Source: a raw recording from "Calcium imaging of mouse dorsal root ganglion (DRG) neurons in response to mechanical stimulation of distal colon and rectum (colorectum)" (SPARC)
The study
The authors image mouse dorsal root ganglia (DRG) ex vivo, still connected to the distal colon and rectum, to characterise how colorectal sensory neurons respond to mechanical and chemical stimuli and where those neurons lie.

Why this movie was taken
It is one of many recordings made to survey ganglia across spinal levels; nobody chose it for what it shows. It films the T12 ganglion of a female mouse, 18.2 weeks, saline group. VGLUT2 sensory neurons express GCaMP6f (brighter when calcium rises); only a small share of a ganglion's neurons serve the colon. The stimulus, read from the file name, is probably graded colorectal distension (steps from 15 to 60 mmHg); onset times are not recorded. Top: widefield fluorescence, reduced in size. Bottom: the same field, aligned, showing each spot's rise over its baseline relative to its surroundings (black none, white 4%), lightly smoothed in space and time. It hides field-wide changes; focus shifts, movement or drifting debris can light it up, and rings or crescents during shifts are probably dust on the optics. 175 frames, 0 to 34.8 s, one in 12 of 2100 kept, so brief events can be missed. Scale is not recorded; the record's pixel size and frame rate don't fit this file.

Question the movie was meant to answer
Do any neurons in this ganglion change their calcium signal during the recording, and if so where and when?

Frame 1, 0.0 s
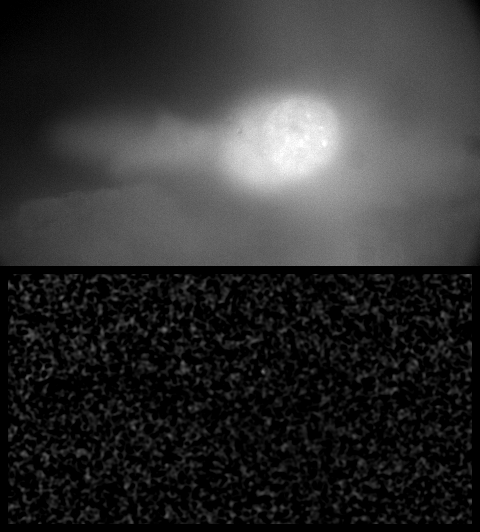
The T12 dorsal root ganglion holds the cell bodies of sensory neurons whose axons split, one branch running to the periphery and the other to the spinal cord. It appears here as a bright oval, because VGLUT2 neurons packed with GCaMP6f sit together, and it tapers on one side into a dimmer band that is probably its nerve or root.

From other work, stretching the colon wall opens mechanically gated channels in afferent endings. Spikes then travel along the splanchnic nerves toward thoracolumbar ganglia and can invade the soma, where voltage-gated calcium channels open and GCaMP6f brightens. Graded distension, if that is the stimulus, would test which neurons respond and at what pressure. At T12 most neurons serve skin, muscle or other viscera, so few responders, or none, would be expected.

The ganglion now looks quiet: the change map shows only faint, fine-grained noise, no stronger over the ganglion than over surrounding tissue. A few somata stand out brightly toward the end away from the band, but a single frame cannot separate high resting calcium from high indicator expression or a sharper focal position. Much of the ganglion is blurred, so activity in deeper neurons could go unseen.

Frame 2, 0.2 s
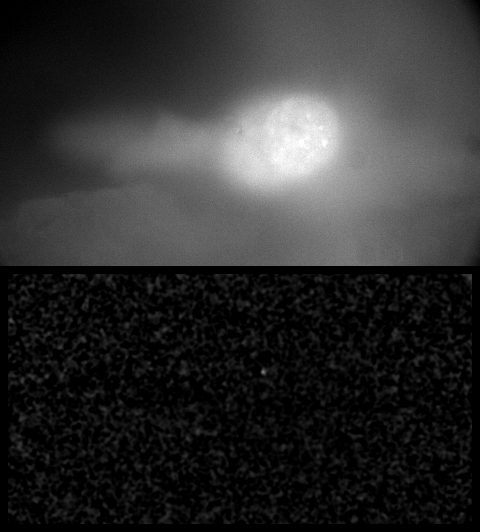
The ganglion remains almost entirely quiet, with no group of neurons brightening together as a shared distension input might produce. The bright somata noted earlier show no rise above their surroundings, so their brightness still says nothing about firing.

The one candidate is a small spot at the ganglion's margin, on the side nearer the dim band. It was barely above the noise at 0.0 s and now stands out a little more clearly. If it is a neuron, a few spikes may have let calcium in through voltage-gated channels, or its calcium may already have been raised when recording began. No distinct cell body is visible there in the fluorescence view, and a slight movement at this steep brightness edge, or a dust speck, could give the same signal, so I would not yet call it a response. The weaker speckle elsewhere probably reflects smoothing at the start of the recording, not calcium falling across the tissue.

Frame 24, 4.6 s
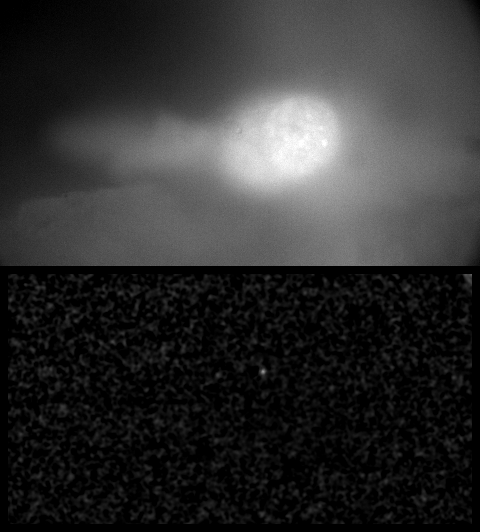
Over these 4.4 s the ganglion shows no new neuronal activity. The change map stays at noise level across the cell bodies, so there is no sign yet of a distension volley reaching the visible neurons. The bright somata keep the same contrast against their neighbours, so neither focus nor resting calcium has visibly changed.

The marginal spot is still there, small and nearly steady at about 2%, with a faint tail to one side from around 3.2 s. From other work on this kind of preparation, GCaMP6f in DRG somata follows single spikes at up to about 4 Hz and stays raised at 8 Hz (PMC6513768), so a brief burst would have decayed long before 4.6 s. A neuron firing steadily, or holding raised calcium, could still explain the spot. However, there is no clear rise and decay and no resolvable soma, so a fixed brightness difference, such as an edge or an object moving over the surface, is more likely than a response.

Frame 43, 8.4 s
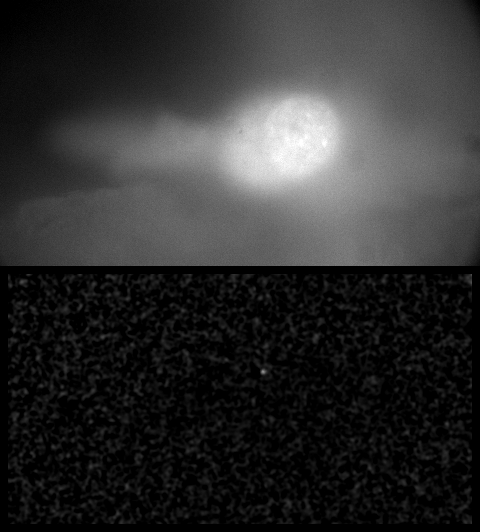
The ganglion stays quiet through these 3.8 s: no soma rises above the noise, and no group of neurons brightens together. If a distension step fell in this window, it evoked no detectable calcium entry in the neurons that can be seen. Because onset times are unknown, this cannot be called a failure to respond. Unresponsive neurons, colonic afferents below threshold and an unstimulated period would look the same, and responders deep in the blurred part could be missed.

The bright somata keep their contrast and position, so the quiet is not produced by a loss of focus or by the ganglion moving.

The spot at the margin persists in the same place at about 2–2.5%. About eight seconds without a clear rise and decay further weakens the case for an evoked transient, although sustained raised calcium in one small cell cannot be excluded. Near the end of the interval a faint dark speck becomes detectable just beside the spot, on the side toward the band, so something may be moving over the surface there.

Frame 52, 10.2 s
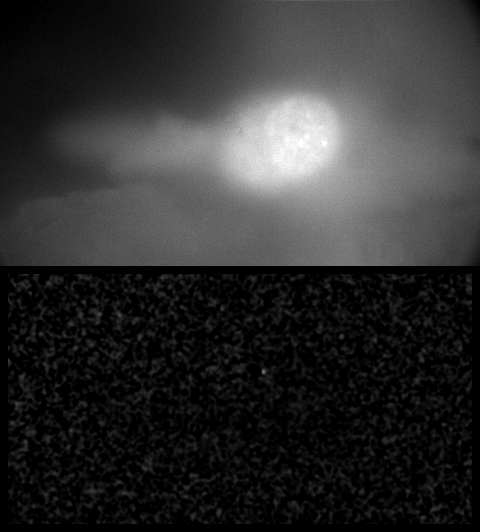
The ganglion's neurons remain quiet over these 1.8 s. No soma rises above the noise and no cluster brightens together, so there is still no sign of calcium entry from a distension volley in the cells that can be seen.

The bright somata keep the same sharpness and position, so the preparation is steady and a strong, sustained response in them should not have been hidden by movement or focus.

The marginal spot stays in place, a little weaker around 9.2 s at about 1.8%, and close to 1.9% again afterwards. That dip is too small to show a neuron's calcium decaying and rising again. Meanwhile the faint dark speck beside it creeps closer, from about one soma's width to roughly half of that. An object moving over the surface next to the spot makes shading of the tissue a more likely cause of changes here than calcium in a cell.

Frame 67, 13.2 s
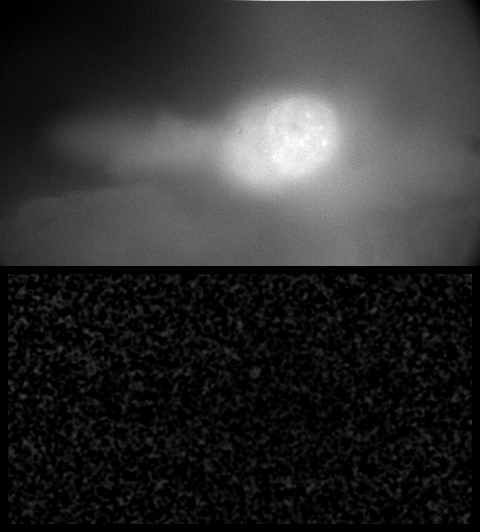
The ganglion's neurons stay quiet over these 3.0 s, with no soma or group of somata rising above the noise, so there is still no sign of distension-evoked calcium entry in the cells that can be seen.

What changes is the marginal spot, and the cause is visible: the dark speck that had been creeping along the ganglion's edge slides over it. The spot weakens from about 10.4 s and is lost by 11.2–11.4 s as the speck reaches it. By about 11.8 s the speck lies squarely on the place, and it is still there at 13.2 s. The tissue there, a few percent brighter relative to its surroundings when uncovered, is now simply shaded. A small neuron that stopped firing would also fade, since GCaMP6f dims within about a second once calcium is cleared, but it would not need a moving object to arrive at that moment. The earlier steady rise is therefore best read as uncovered tissue, not a firing neuron.

The bright somata keep their position and sharpness, so the ganglion itself has not moved appreciably.

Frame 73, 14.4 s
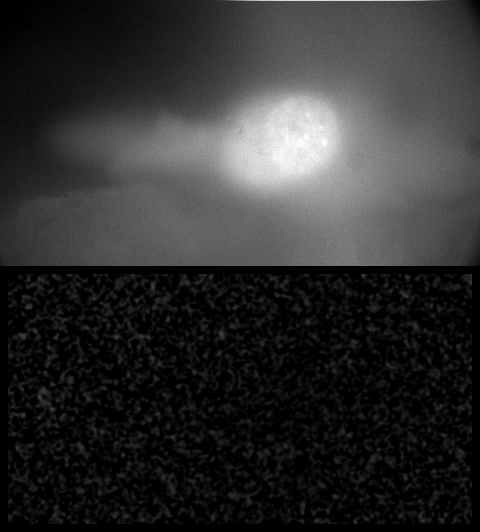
The ganglion's neurons stay quiet over these 1.2 s: no soma rises above the noise, and no group brightens together. The marginal spot does not return, because the dark speck still lies over that place. Its continued absence therefore reports shaded tissue and says nothing about a cell clearing its calcium.

The bright somata remain distinct while the change map over them stays flat. Their brightness therefore looks like a standing property, such as strong indicator expression, high resting calcium or good focus, rather than new firing.

At 14.4 s a faint patch shows near the far tip of the dim band, away from the ganglion. It is barely above the surrounding speckle and no cell body is seen there, so it is probably noise or slight movement of the band's edge rather than calcium rising in axons. If a distension step is under way, it has not recruited any neuron detectable here.

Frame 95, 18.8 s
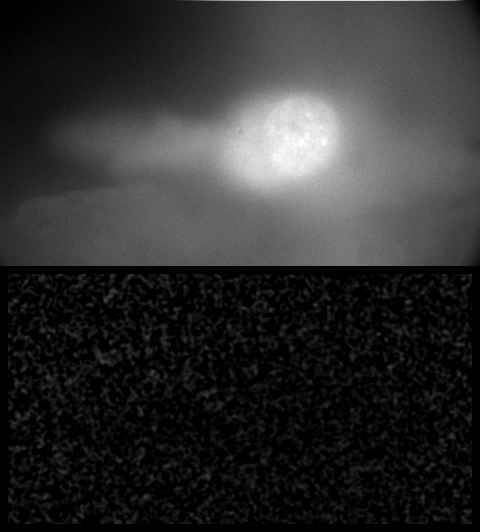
The ganglion's neurons stay quiet over these 4.4 s. The bright somata keep their relative brightness and none rises above the noise. The dark speck stays over the marginal site, so no signal returns there. GCaMP6f stays raised during trains of spikes (PMC6513768), long enough to span several of these frames, so a strong, sustained volley into the visible cells is unlikely. A single weak transient, or one diluted by the haze of out-of-focus neurons, could still be missed.

The brightest signal of the interval lies away from the ganglion: a small spot in the dark surroundings beyond the band appears at about 16.2–16.4 s, reaches nearly 2% and is gone within about half a second. No somata are seen there, so a passing fluorescent particle is likelier than calcium.

The faint patch at the tip of the dim band does not strengthen, which supports noise or slight movement over calcium in axons. By 18.8 s the whole preparation has begun to slide very slightly, by about a tenth of a soma's width, and the equally faint patches in the dark surroundings beside the band are probably noise. Without stimulus times, this quiet still cannot separate non-responding neurons from an unstimulated period.

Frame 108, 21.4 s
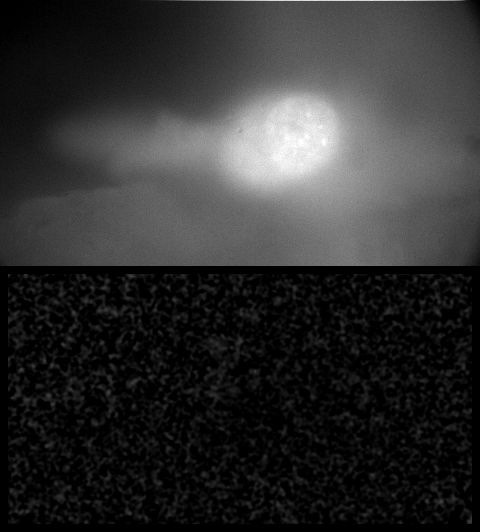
The ganglion's neurons stay quiet over these 2.6 s. The bright somata keep their relative brightness, and none rises above the noise, so no distension-evoked calcium entry can be detected in the cells that are resolved. The dark speck still shades the marginal site.

The whole preparation, ganglion, band and neighbouring tissue together, slides slightly in one direction, reaching about a sixth of a soma's width by 21.4 s. Ex vivo, pull from the attached gut or a change in fluid flow could do this, but these frames cannot tell which.

A weak, diffuse haze appears at and just outside the ganglion's margin where it meets the band, first around 19.2 s and again at 21.4 s. A responding neuron would be expected to give a compact, soma-sized signal, whereas this haze is broad, barely above the speckle and follows a steep brightness edge with no cell body visible. Since it comes while that edge is displaced, movement is the likeliest cause. Calcium rising in deep, blurred neurons could also look diffuse, but would not be expected to track the displacement.

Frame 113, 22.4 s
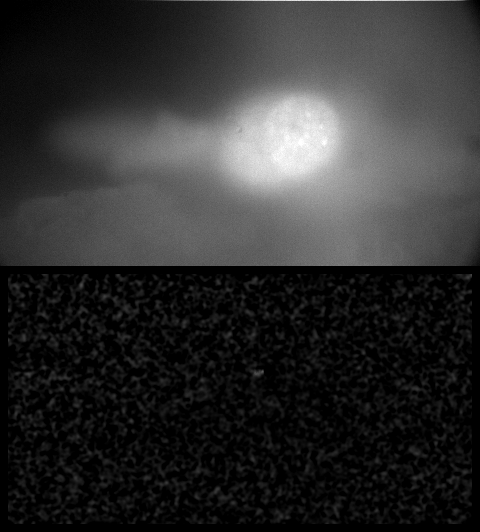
The marginal site brightens again, but as tissue being uncovered rather than as a neuron firing. A small signal is barely visible at 21.6 s, becomes clearer by about 22.0 s and reaches about 1.4% by 22.4 s, at the same place as the early spot. Over the same second the dark speck that had covered it starts to slide along the ganglion's edge, away from the band. The signal is flattened and wedge-shaped and begins on the flank nearest the band, where a speck moving the other way uncovers tissue first. Calcium in a soma would be expected to rise across a stable, rounded outline.

A neuron firing beneath the speck cannot be strictly excluded, but no soma visibly brightens there in the fluorescence view and the speck's departure is enough to explain the rise. The other visible neurons stay quiet, so no shared volley is evident.

The diffuse marginal haze of 21.4 s is gone by 22.0 s, which weakens the idea of sustained activity in deep neurons there.

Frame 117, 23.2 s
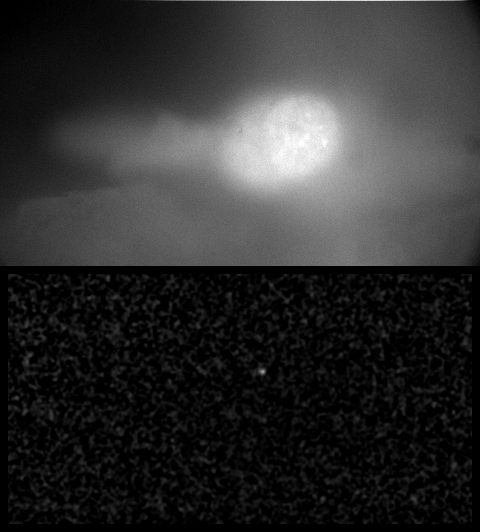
The signal inside the ganglion's margin strengthens as the dark speck clears it, which fits unshaded tissue and not a neuron filling with calcium. From 22.4 s it brightens as a flattened streak, clearest around 22.8–23.0 s with a tail toward the band, and by 23.2 s a small, compact spot remains. Meanwhile the speck moves steadily along the ganglion's edge, away from the band, by about one soma's width. The signal spreads in the same direction, following the speck's trailing side. A firing soma would be expected to brighten and dim in place, within a stable outline. By 23.2 s the site has levelled near 2.4%, about the strength it had before the speck arrived, which fits a return to its uncovered brightness.

The preparation also starts to slide back toward its earlier position, while the bright somata keep their sharpness and none rises above the noise. No group of neurons brightens together, so there is still no sign of a shared distension response.

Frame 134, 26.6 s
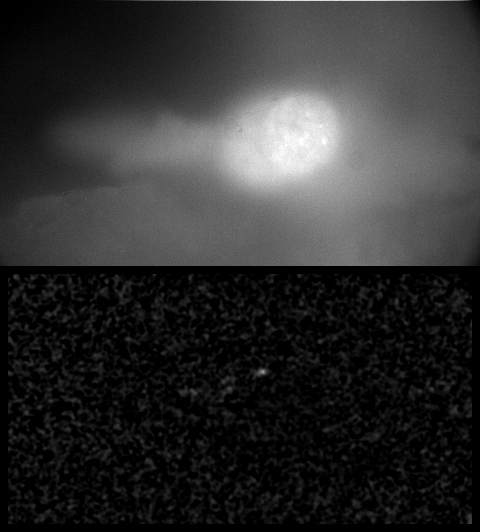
The site inside the ganglion's margin holds steady as uncovered tissue: from 23.2 to 26.6 s it stays compact at 2–2.6%, with a short tail toward the band that comes and goes. The dark speck that had covered it moves on along the margin and settles roughly two soma widths away. A small neuron firing repeatedly, with calcium entry balancing clearance, could also produce a plateau. But this plateau began as the speck left, matches the early level at the same place, and comes with no soma brightening in the fluorescence view, so it is very probably not calcium.

From about 24.6 s the whole preparation slides again in the same direction as before, by about a quarter of a soma's width at 26.6 s. Faint patches then appear where the band meets the ganglion, clear from about 25.4 s. Calcium in axons is conceivable, but their weak, irregular form near sloping brightness edges, and their arrival with the slide, fit tissue movement. A distending or contracting gut pulling on the nerve could cause such a slide, though that is a guess. The bright somata stay quiet, so no shared distension response is evident.

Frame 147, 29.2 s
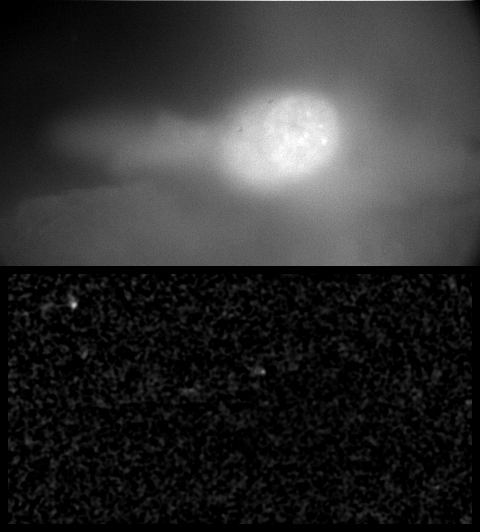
The marginal site behaves as tissue that a passing object covers and uncovers. It is compact at 27.0 s, almost lost in the noise from 27.4 s until just after 28.0 s, and back in the same place by 28.6–28.8 s. Over those moments the dark speck swings back along the margin, sits over the site from 27.4 to about 28.2 s and moves off again by 28.8 s. A soma could clear its calcium and fire again, but the dip coincides with the speck's return and the recovery with its departure, so shading explains both. A neuron under it remains possible only as a separate, unseen event.

At 29.2 s a brighter spot appears abruptly in the dark surroundings beyond the band, well away from the ganglion. It is also visible in the fluorescence view, and no neuronal cell bodies are seen there, so drifting fluorescent debris is more likely than calcium.

The preparation stays displaced by about a third of a soma's width, and the weak patches along the band persist with it without strengthening, which does not suggest a growing axonal signal. The bright somata stay quiet, with no shared distension response.

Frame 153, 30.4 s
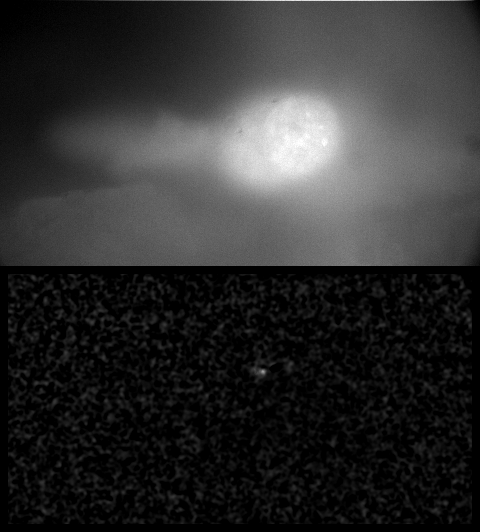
The ganglion's neurons still show no convincing calcium response. The marginal site stays uncovered and bright throughout, at 2–2.5%, with an irregular outline and a faint patch to one side. Over the same interval the dark speck moves further from it along the ganglion's edge. Bright tissue left uncovered gives a lasting local rise without any calcium entry, and no soma brightens there.

Beyond the band, the spot of 29.2 s is replaced at 29.4 s by one nearer the band, and both are lost by 29.8 s. In the fluorescence view a single faint particle appears at each place in turn, so this is probably one piece of debris drifting past, not two cells.

The preparation slides back most of the way toward its earlier position between about 29.2 and 29.8 s, and the weak patches along the band fade into the noise with it. Their coming and going with the displacement makes tissue movement the best explanation and leaves no evidence of axonal activity. No group of somata brightens together, so no distension volley is evident.

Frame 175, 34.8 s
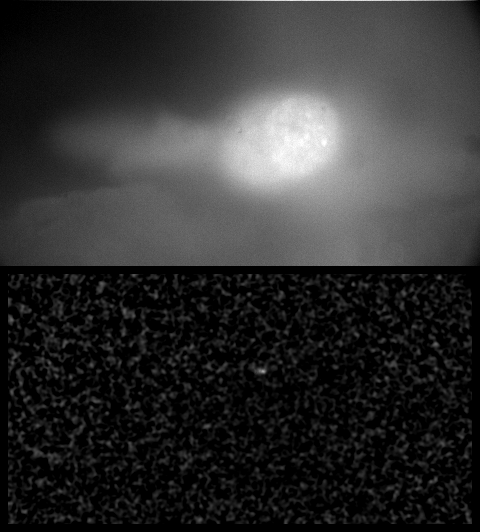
The ganglion's neurons end the recording with no calcium response that can be identified. The marginal site persists from 30.4 to 34.8 s without a rise and decay. At 31.2–31.8 s a faint streak also extends from it along the ganglion, away from the band, and is gone by 32.6 s. The dark speck is then travelling that way along the margin, and it is no longer seen there after about 32.6 s. With the speck gone, the site is as bright relative to its surroundings as it was at the start, before the speck covered it. Its apparent rises were therefore the uncovered state of ordinary tissue, and a firing neuron is not needed to explain them.

The bright somata stay in place and none rises above the noise. The coarser speckle across the field at 34.8 s is probably reduced smoothing at the recording's end.

Over these 35 s, then, no visible neuron gives a response. Few colonic neurons at T12 would fit, since tracing work places the mouse distal colorectum's thoracolumbar supply mainly in T13–L1 (PMC6513768). So would an unstimulated period, subthreshold distension, or responders hidden in the blur.

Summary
The T12 ganglion houses sensory somata whose spikes, if they invade the soma, open voltage-gated calcium channels and brighten GCaMP6f. Distension of the colon, if applied, should recruit the few colonic neurons here through the splanchnic nerves. Over 34.8 s the resolved somata stay quiet, with no group brightening together.

One small site at the ganglion's margin, toward the band, looks raised by about 2–2.5% from 0 to about 10 s, is lost from 11.2 s, returns at about 22 s, dips at 27.4–28.0 s, and persists to the end. A dark speck explains each change: it slides over the site at 11.2–11.8 s, leaves at about 22 s, swings back over it at 27.4–28.2 s, then travels off along the margin until about 32.6 s. The site is as bright at the end as at the start, so the apparent rise is uncovered tissue, not calcium. The whole preparation also slides by up to a third of a soma's width, around 18–23 s and 24.6–29.4 s. The haze at the margin and the patches along the band come and go with these slides. Brief spots beyond the band at 16.4 s and 29.2–29.4 s were probably drifting debris.

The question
No neuron shows a calcium change that can be identified. The only compact, lasting signal is the marginal site, and it is an artefact of the moving speck. The resolved somata vary by no more than about 1%, so a sustained rise of 2% in them should have been seen. The movie answers the question for those cells but cannot show that the ganglion failed to respond to distension: stimulus times are unknown, much of the ganglion is blurred, and only one frame in 12 is kept. Published work on this type of preparation used 5 s steps from 15 to 60 mmHg (PMC6513768); the same protocol would last 20 s, but nothing here shows when it ran.

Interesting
1. The dark speck creeps, halts, reverses and then leaves along the ganglion's edge. It may be debris in the bath, or a clump of blood cells in a surface vessel; its path along the margin would fit either, and I have low confidence in choosing. Imaging with a vessel dye, or at the wavelengths haemoglobin absorbs, would separate them.

2. A few somata stay much brighter than their neighbours without transients, and similarly placed bright somata appear in a shear recording of the same ganglion. In another recording that focuses on the half toward the band, they are blurred. Focus therefore contributes, and higher indicator expression or resting calcium may too. Optical sectioning with a calcium-independent reference fluorophore would separate these.

3. The resolved somata show no obvious spontaneous activity. This could reflect low resting excitability, expected in uninjured ganglia from other work, or poor viability or sensitivity. I am moderately sure of the quiet, not of its cause. Applying high potassium, or stimulating the nerve electrically, at the end would show whether they can respond.

4. The preparation slides twice and returns. Pull from a distending or contracting colon is one guess, bath flow another. Recording intraluminal pressure with the frames would test whether the slides mark the stimulus.

